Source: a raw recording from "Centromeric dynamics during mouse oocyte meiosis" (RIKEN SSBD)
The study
A collection of confocal time-lapses of mouse oocytes, made to follow SUMO, PIAS ligases, Sgo2 and PP2A at centromeres, and centromeric cohesion, during meiosis. This is one recording of many, and it was not chosen for what it shows.

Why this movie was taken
The file name ties it to Figure 2A. The oocyte expresses mNeonGreen-CENP-C without a PIAS1 part. Other movies in the set use CENP-C fused to PIAS1 or to its dominant-negative C350S form, so this one is probably the comparison condition (inferred, not stated). Left panel: fluorescence, a maximum projection of 10 planes 2.7 µm apart; green is mNeonGreen-CENP-C (CENP-C is a centromere protein), magenta is H2B-mCherry (chromosomes). Right panel: transmitted light, middle plane only. Field 30 µm, 0.068 µm per original pixel. 59 frames about 15 min apart, 0 to 872.7 min; 3 are missing and black. Time zero is the first frame; its stage is not recorded, and no treatment time is given. Whole-field jumps are probably re-centring. Images are smoothed, with gamma 0.8 and fixed contrast per channel; bleaching is uncorrected. Depth is lost in the projection.

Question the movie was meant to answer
How do the chromosomes and the CENP-C signal behave over time in an oocyte expressing this fusion without PIAS1?

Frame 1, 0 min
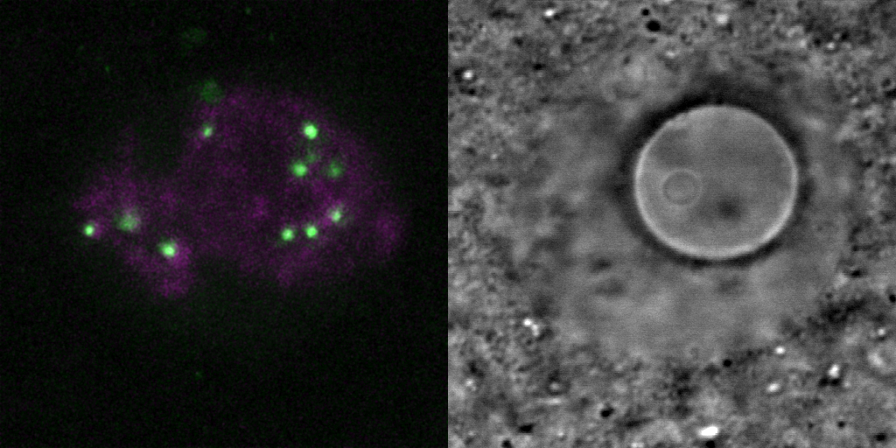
This is a fully formed mouse oocyte nucleus, the germinal vesicle, still in the prophase I arrest. The large sphere in transmitted light, about 11 µm across with a small vacuole, is the nucleolus. It sits in smooth nucleoplasm surrounded by granular cytoplasm, so the envelope is probably intact.

H2B-mCherry shows decondensed chromatin spread over and around the nucleolus, with a lobe to one side and no individual bivalents. Whether the chromatin forms a full perinucleolar ring cannot be judged in projection.

The oocyte holds 20 bivalents, hence 40 homologous centromeres, each a sister pair. CENP-C, which anchors the kinetochore to centromeric chromatin, marks only about a dozen clear foci. Mouse centromeres lie near chromosome ends and cluster in chromocentres, so several probably share a focus; others may be faint or outside the planes. The fusion has two weaker pools: a haze slightly above cytoplasm throughout the nucleus, probably soluble protein, and a diffuse patch without H2B-mCherry at the nuclear edge. Acentriolar microtubule-organising centres (MTOCs) sit there in other mouse oocytes (PMC4501430), so the patch may be one, though no MTOC marker is present.

In other mouse oocytes, resumption driven by CDK1 breaks down the envelope, condenses bivalents and builds a spindle. Homologues then separate at anaphase I, while Sgo2–PP2A protects centromeric cohesion so that sisters stay paired until meiosis II. As the probable comparison for CENP-C–PIAS1, which would direct SUMO ligase to centromeres, this oocyte should show chromosome behaviour without that targeting.

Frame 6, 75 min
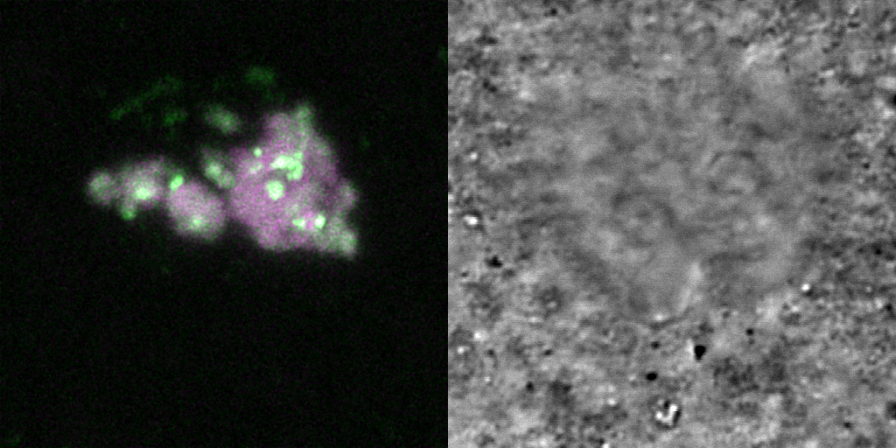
The oocyte has resumed meiosis. Germinal vesicle breakdown falls between 60 and 75 min, probably driven by CDK1–cyclin B phosphorylating lamins, pores and condensin regulators. The smooth envelope outline, clear from 15 to 45 min, confirms that the nucleus was intact. By 75 min both envelope and nucleolus have disappeared, leaving a poorly bounded area within granular cytoplasm.

Preparation was already visible at 60 min: CENP-C foci elongated or broke into subclusters, and the faint nuclear CENP-C haze strengthened while ending sharply at the nuclear border. That favours import of soluble fusion over an already leaking envelope.

By 75 min chromatin has collapsed into bright, compact H2B-mCherry clumps where the nucleolus and side lobe were, without separable bivalents. Packing accounts for at least part of the brightening. CENP-C now also coats chromatin unevenly around brighter centromeric foci while the haze has gone, so soluble fusion may have bound chromosome arms. Bleed-through could contribute, but the patchy ratio argues against it alone.

The extrachromosomal CENP-C patch spreads into several fragments along one side of the nucleus by 45–60 min and into streaks there at 75 min. In other mouse oocytes, dynein stretches MTOCs into fragmented ribbons along the envelope at this stage (PMC4501430), which strengthens the guess that this fusion marks MTOCs.

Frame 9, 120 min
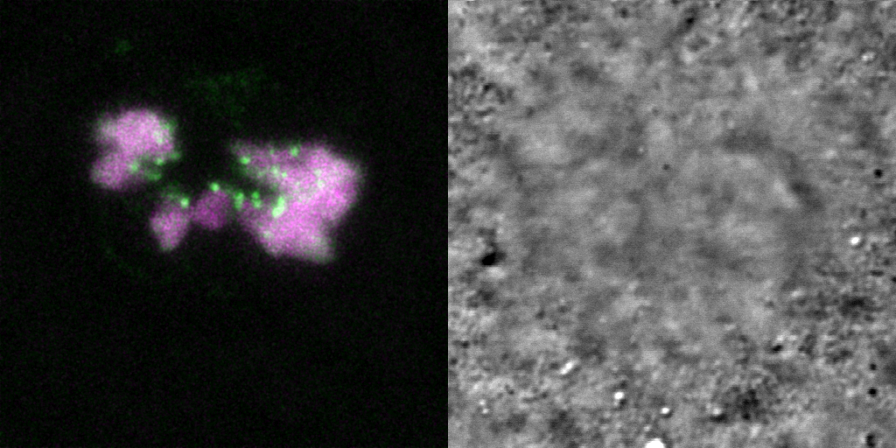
The oocyte has entered early prometaphase I: its clustered centromeres are coming apart while the chromosomes spread around a central clear space. CENP-C was still in large clumps at 90 min, but by 105 min these had resolved into many small foci, probably separate centromeres leaving the chromocentres. One or two larger clusters persist.

By 120 min most foci lie on the chromatin faces bordering a gap about 4 µm wide, with arms pointing outward, so chromatin forms a partial horseshoe. In other mouse oocytes, microtubules form a central ball soon after envelope breakdown, and chromosomes move onto its surface. Such a ball probably explains this arrangement, but tubulin is unlabelled. Small lumps bridging the two main masses may be one or a few bivalents; no plate has formed.

The CENP-C coat on arms has weakened relative to H2B-mCherry while centromeric foci remain distinct, suggesting loss of loosely bound fusion, although bleaching may contribute. The extrachromosomal CENP-C fragments persist on one side of the chromatin, and by 105 min faint ones also lie on the other. MTOC fragments distributing around a microtubule ball would look like this.

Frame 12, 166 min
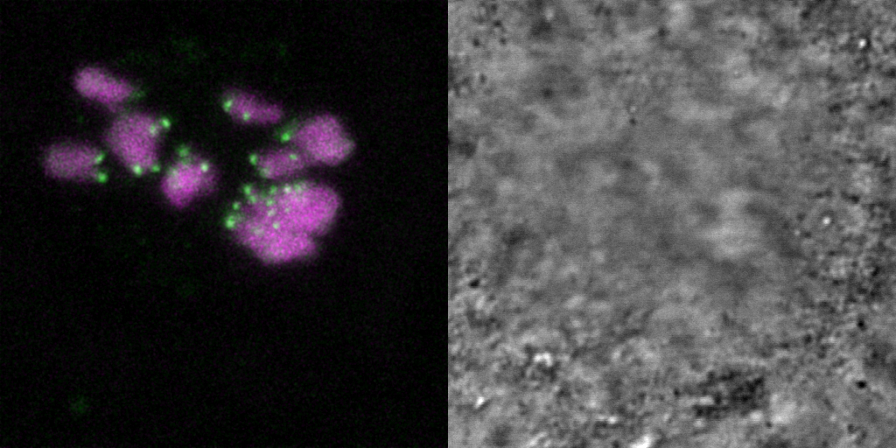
The oocyte is individualising its chromosomes in prometaphase I. The larger CENP-C cluster breaks into discrete foci by 135 min. The left chromatin mass then divides into three bodies, and the right mass sheds a rod at about 150 min and two more pieces by 166 min. About eight bodies are now visible. With 20 bivalents, several must be groups, especially the largest, which carries a dozen or so foci. Continued condensation and outward push from growing microtubules probably drive this, but neither is shown directly.

Some small bodies look like single bivalents: the outermost left one carries two foci at its inner end, probably its two homologous centromeres. Both face the central gap, with arms outward, so homologues are not yet visibly pulled to opposite poles and no plate exists. Projection could hide depth separation.

The CENP-C coat on arms has fallen to about half its level at 75 min but is still present, while centromeric foci have dimmed by only about a fifth. That difference favours loss of loosely bound fusion over bleaching alone.

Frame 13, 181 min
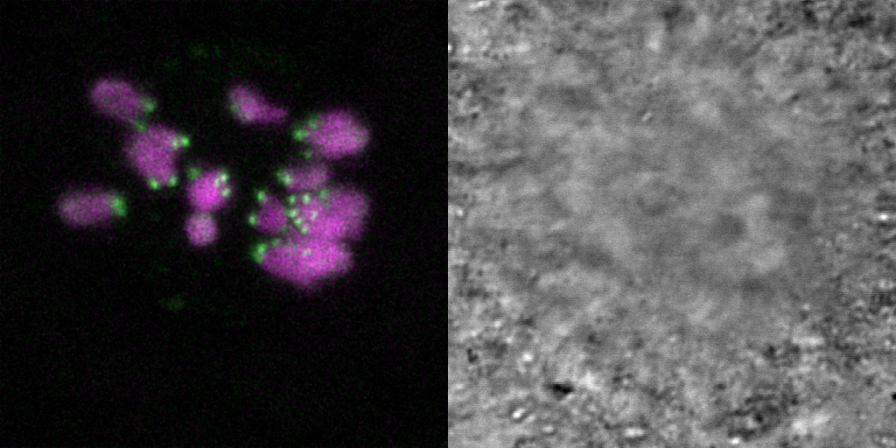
The oocyte continues to individualise its bivalents in prometaphase I, now mainly within the largest group. By 181 min that mass has opened into two lobes and a small body carrying two CENP-C foci on its inner side, probably one bivalent with its homologous centromeres. A round body also emerges beside the central-left chromosome. It has no clear CENP-C focus, so it may be a bivalent seen end-on or with its centromeres between planes. About ten or eleven bodies are distinguishable, still fewer than 20 bivalents.

The outermost left body has shifted about 2 µm relative to its neighbours, so chromosomes move individually, probably along or pushed by unlabelled microtubules. Its two foci now overlap, while those on the upper rod have dimmed; rotation or depth could explain both, so neither shows centromere loss.

Most visible centromeres still face the central space with arms outward. Stable bipolar attachment is therefore not evident, and no plate has formed.

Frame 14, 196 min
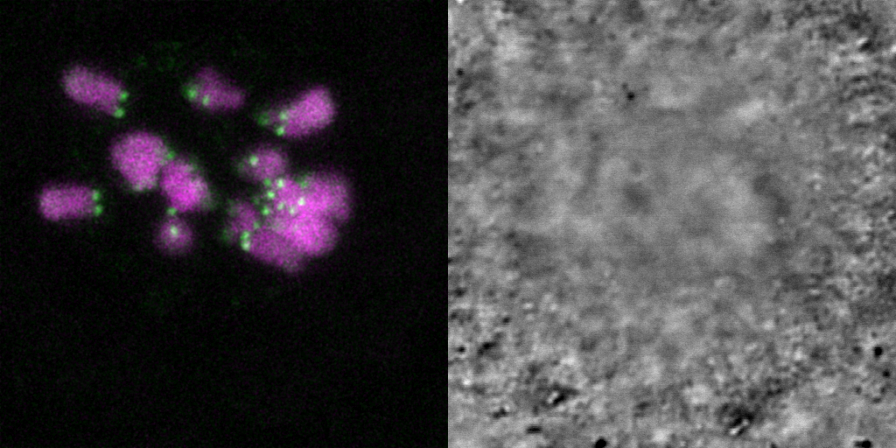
The oocyte remains in prometaphase I, with bivalents turning and shifting individually while centromeres mostly face inward. No net individualisation is clear: about ten bodies remain, and the two lobes of the largest group overlap again, so their earlier opening may have been partly a matter of viewing angle.

CENP-C foci that had dimmed or merged have reappeared: two on the upper rod and two about 1 µm apart on the outermost left body. The round body now shows a focus, supporting a bivalent seen end-on with its centromeres previously out of plane. Conversely, the central-left bodies lose several distinct foci, more likely by rotation or depth than by CENP-C loss.

On the isolated rods, paired foci still share the inner end, consistent with homologous centromeres lying side by side. Homologues pulled toward opposite poles would normally place them at opposite ends, so bipolar tension is probably not yet established on these bivalents.

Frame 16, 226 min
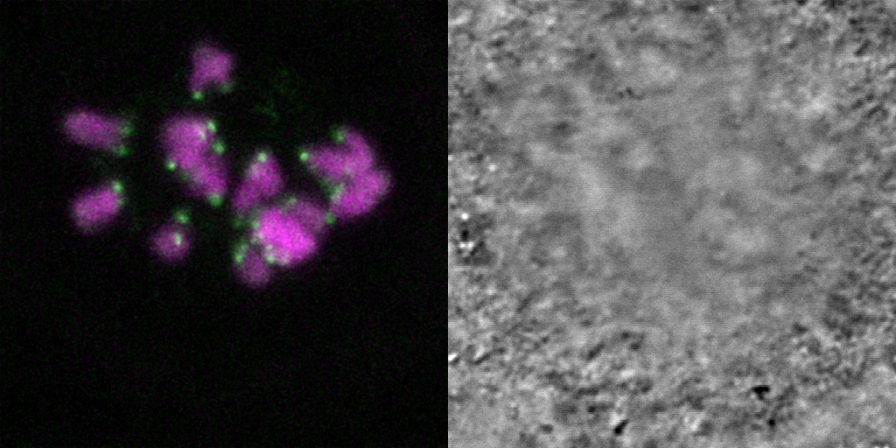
The oocyte is breaking up its largest chromosome group, and some bivalents now look as if forces are pulling on their centromeres. By 211 min this group has released a round body with inward-facing CENP-C foci and a smaller one with foci on two sides. By 226 min the round body lies against the neighbouring rod, so bivalents also regroup.

The uppermost bivalent changes most. It becomes triangular, then two-legged, and its two CENP-C foci, about 1 µm apart at 196 min, now sit on separate leg tips about 2 µm apart. Homologous centromeres are probably moving apart while arm chiasmata hold the bivalent together. Other bodies taper to a CENP-C-capped point, consistent with microtubule pulling at kinetochores, although rotation could contribute and tubulin is unlabelled.

Both legs still point inward, and the left rods keep paired inner foci. The oocyte thus remains in prometaphase I, without clear biorientation or a plate.

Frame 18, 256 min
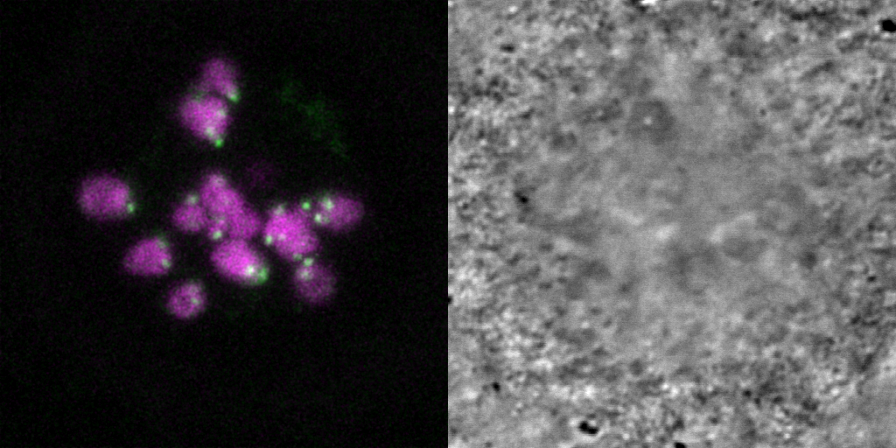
The oocyte stays in prometaphase I, but its chromosomes are being rearranged on a larger scale. By 241 min, the central-left group has broken up: one part probably moves up beside the uppermost bivalent, while small bodies form a chain inward. The right mass also sheds an oval body with CENP-C foci at its inner end. By 256 min, about a dozen bodies are distinguishable, still fewer than 20 bivalents, and several lie in the middle, so the horseshoe has largely been lost. Microtubules sorting and carrying chromosomes probably explain this; projection could place surface chromosomes over the centre.

Centromere direction is becoming less uniform: one large oval carries its foci at the end facing the lower-right bodies, while the left and far-right bodies keep theirs inward. One CENP-C focus sits just off visible chromatin, suggesting pulling or a weakly labelled centromeric tip.

The uppermost bivalent's two-legged form is no longer clear, so my inference of homologous centromeres separating there remains tentative. Neither biorientation nor a plate is evident.

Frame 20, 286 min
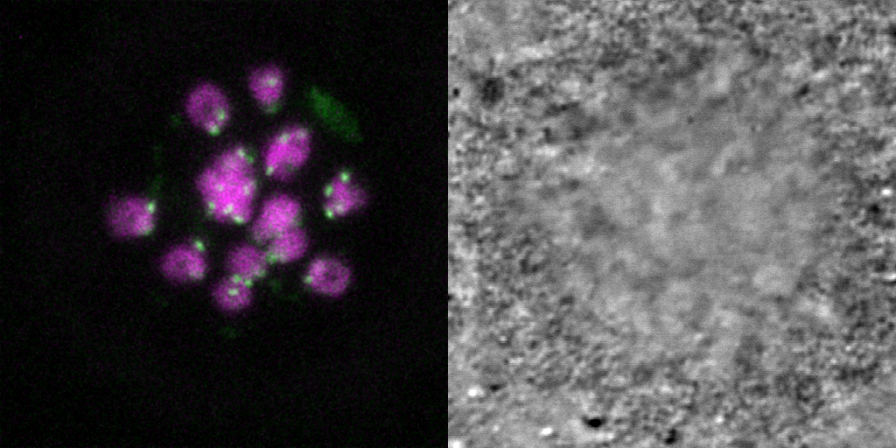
The oocyte is still in prometaphase I, and its chromosomes redistribute from an uneven cluster into a rounder array: single bodies surround a compact central group. That group forms a chain at 271 min, then gathers into one mass with about eight CENP-C foci, while the neighbouring mass separates into two bodies. About a dozen bodies remain distinguishable, so individualisation has not clearly advanced. Microtubule-driven sorting probably explains the regrouping, though projection may create part of the array.

The peripheral left and lower-right bodies keep their centromeres inward. Elsewhere, one oval now has foci near both ends, a candidate for homologues being pulled apart, but it may contain overlapping bivalents. A CENP-C focus projects from the lower-left body, making a weakly H2B-labelled centromeric tip or local pulling plausible. Biorientation remains unproven, without a plate.

The extrachromosomal CENP-C fragments gather: by 271–286 min most lie in one sharp-edged bar about 5 µm long, some 8 µm from the centre of the array, with a few faint fragments along the opposite and lower edges. In other mouse oocytes, MTOC fragments regroup and merge into two poles (PMC4501430), so the bar is probably a forming spindle pole rather than a mere aggregate. Pericentrin is not labelled to confirm this.

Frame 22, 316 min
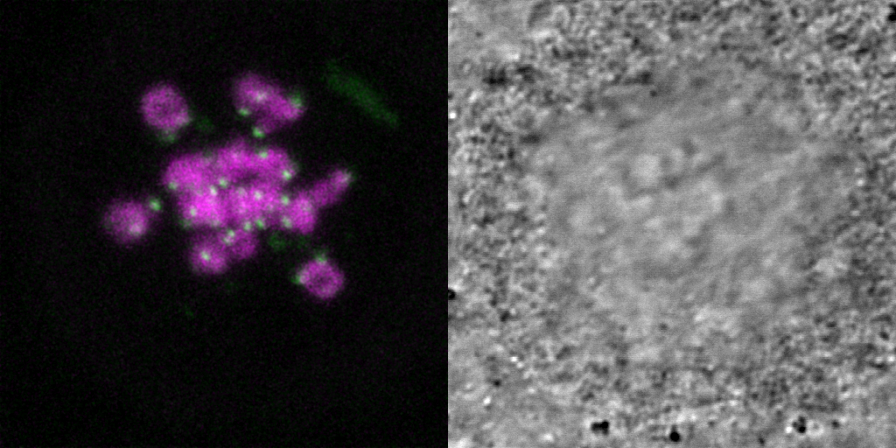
The oocyte is drawing its scattered bivalents toward the centre, the first sign of collective congression in this prometaphase I. By 301 min the inner bodies coalesce, and by 316 min they form an irregular mass about 10 by 6 µm carrying well over a dozen CENP-C foci, with only about five bodies or pairs still around it. Microtubule motors and kinetochore attachment probably drive this. Projection may exaggerate the crowding, and foci lie throughout the mass, so it is not yet a plate.

The far-right bivalent changes most: its foci, on one side at 286 min, lie at opposite ends about 2.5 µm apart at 301 min. By 316 min what is probably the same body points into the mass with one centromere outward, the best candidate so far for homologues under opposing pull. Elsewhere the lower-right body, ring-like and perhaps held by two chiasmata, still has both foci facing inward, so biorientation is at most patchy.

The extrachromosomal CENP-C bar lengthens to about 6 µm and dims. It now stands 10–11 µm from the centre of the array instead of 8 µm, consistent with a pole moving outward, though turning of the array could also lengthen this projected distance.

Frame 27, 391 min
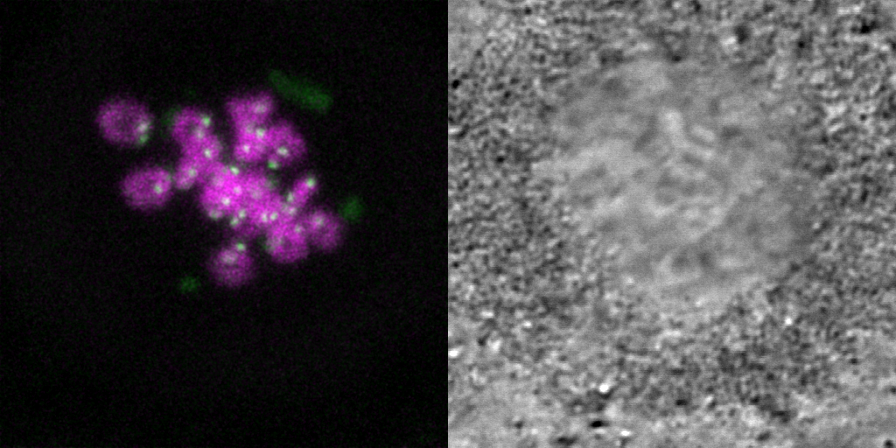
The oocyte goes on gathering its bivalents, now into a ragged band across what is probably already a two-ended spindle. Between 316 and 376 min the chromosome array changes from nearly round to almost twice as long as wide, and its long axis settles nearly parallel to the CENP-C bar, which stays 8–10 µm away. A plate should lie like this relative to a pole. A small CENP-C body stands 7–9 µm away on the far side, and another joins the right edge by 376 min; these may be the opposite pole, parts of one broad pole, or MTOCs still unmerged.

This supports continued congression, not a finished plate: CENP-C foci lie throughout the band, and both left bivalents stay peripheral with paired centromeres facing inward. By 391 min the array loosens into an upper cluster, a left chain and an oblique central mass. Unstable attachments could explain this, although a changing viewing angle may exaggerate it.

The right-hand rod is now the strongest candidate for a stretched bivalent. Its CENP-C foci lie about 2.5 µm apart near opposite ends at 346 and 361 min, and the rod points along the presumed pole axis; overlap makes this less clear later.

The chromosomes lie in a roughly round, granule-poor zone, so any spindle is still short, though microtubules are unlabelled.

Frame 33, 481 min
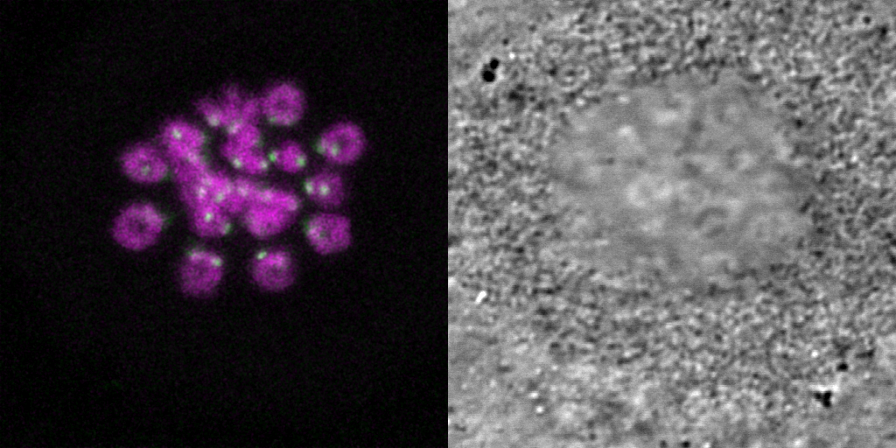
The oocyte probably turns its spindle toward an end-on view, so the ragged band opens into a rosette. From 391 to 421 min the array becomes nearly round while the CENP-C bar shortens and moves closer. By 436–451 min arcs of this pole material lie against the upper and right edges of the chromosomes, and by 481 min none remains visible. A pole ring tipping over or under the plate would do this, hidden by the chromosomes or beyond the imaged depth, while centromeric foci persist.

Single bodies surround a crowded centre by 421 min, and between 466 and 481 min those on the right also separate, leaving about ten at the rim with arms outward and CENP-C foci mostly inward. In other mouse oocytes, chromosomes form such a prometaphase belt around the future spindle equator before biorienting (PMC12457643). A belt seen nearly end-on fits, though the filled centre shows some bivalents already lie inside it. In this view, separation along the spindle axis is hidden.

Several rim bivalents now show hollow centres, probably rings held by two chiasmata. One body stays V-shaped with foci at its inner end, perhaps homologues joined near their centromeres. A small right-hand body carries foci at opposite ends, about 2 µm apart, a candidate for biorientation. No anaphase has begun.

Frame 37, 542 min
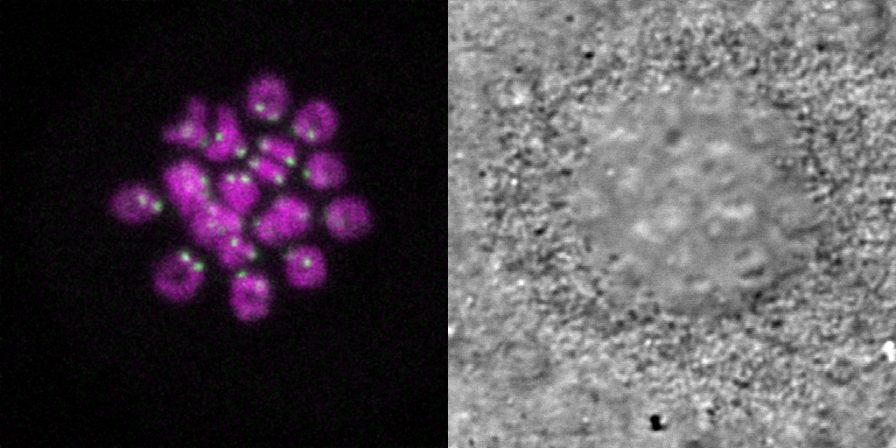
The oocyte has separated its bivalents further while keeping the rosette, so it is still in meiosis I before anaphase, in late prometaphase or early metaphase. The upper cluster opens into forked bodies by 527 min. By 542 min about 17 bodies or lobes can be distinguished, close to the expected 20 bivalents, with the rest probably overlapping in the crowded centre. The whole rosette also turns by roughly 20° with its neighbours in order, as chromosomes held in one spindle would.

Rim bivalents keep their CENP-C foci inward and arms outward, often paired about 1 µm apart, and the lower-left one stays ring-shaped, consistent with intact chiasmata. This steady arrangement fits an equatorial belt seen nearly end-on, as does the round granule-poor zone, though an unelongated spindle would look similar.

Two small inner bivalents now lie in parallel, each with CENP-C foci near opposite ends, about 2 µm apart, suggesting opposing pull. In other mouse oocytes, inner bivalents stretch before those at the rim (PMC12457643). However, if the view is end-on, this stretch lies across the spindle axis, so these candidates and the end-on reading do not fit together easily unless the axis is tilted. Dimming of far-right foci is probably depth, not CENP-C loss.

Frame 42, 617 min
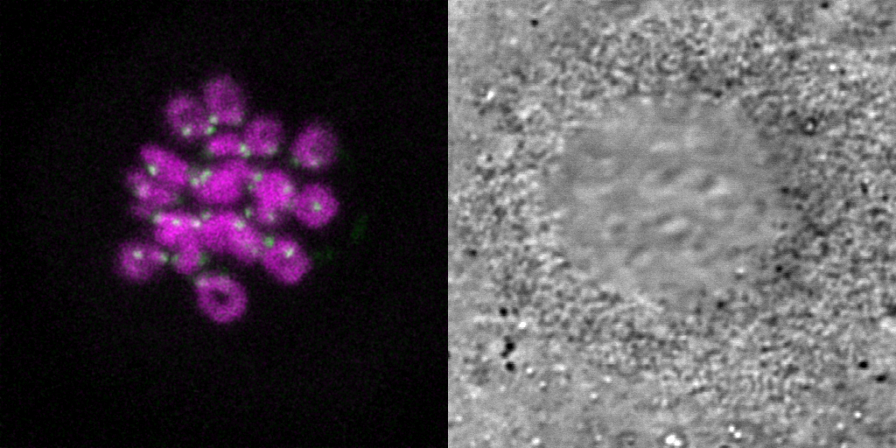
The oocyte keeps turning its whole rosette, by a further 40° or so, with the bivalents in nearly the same neighbour order, so they behave as one mechanically linked array. The left rim bivalent moves toward the lower left, the lower-left ring to the bottom, and the oblique inner row becomes nearly horizontal. A spindle turning as a unit probably explains this, but the whole oocyte could be rolling.

Inside, bivalents align into rows by 557–572 min, and by 617 min a clear lane with CENP-C foci along its edges separates two of them. Microtubule bundles could occupy it, but it is not anaphase: rim bivalents still surround both rows, and the bottom ring stays closed, implying chiasmata and arm cohesion persist. About nine hours after envelope breakdown, separase has therefore probably not acted, and the oocyte remains in late prometaphase or metaphase I.

Faint extrachromosomal CENP-C patches return beside the array by 617 min. A pole ring tipping back out from over or under the chromosomes would explain this better than dispersal and reassembly.

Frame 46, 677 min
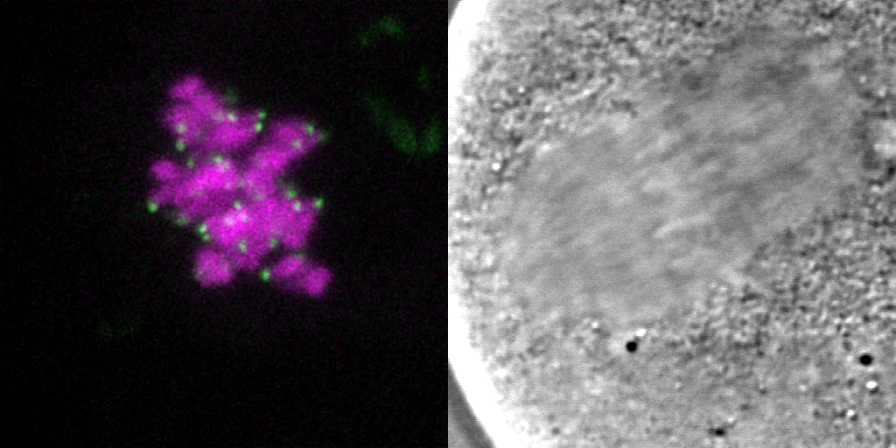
The oocyte has a metaphase I-like spindle, and the spindle is turning from a nearly end-on view toward a side view. The round granule-poor zone, about 15 µm across, lengthens steadily to about 25 by 13 µm with striations along its axis, probably microtubule bundles. Tilting explains much of this, though real elongation may contribute.

The rosette turns into an irregular band across the spindle middle. By 662–677 min many CENP-C foci lie along its two pole-facing edges, with the bivalents between them parallel to the axis. Most bivalents are therefore probably bioriented, with chiasmata resisting opposite pulls. The bottom ring becomes a narrow rod, as expected when turned edge-on. No anaphase gap has opened.

The cell edge approaches one pole, consistent with spindle migration, although oocyte rolling could contribute.

Extrachromosomal CENP-C appears as arcs from 632 min and by 662 min as a broken ring about 8 µm across at one pole, with a faint patch near the other by 677 min. Its place at the ends of the striated zone makes association with pole material, such as the MTOC ring, the best reading.

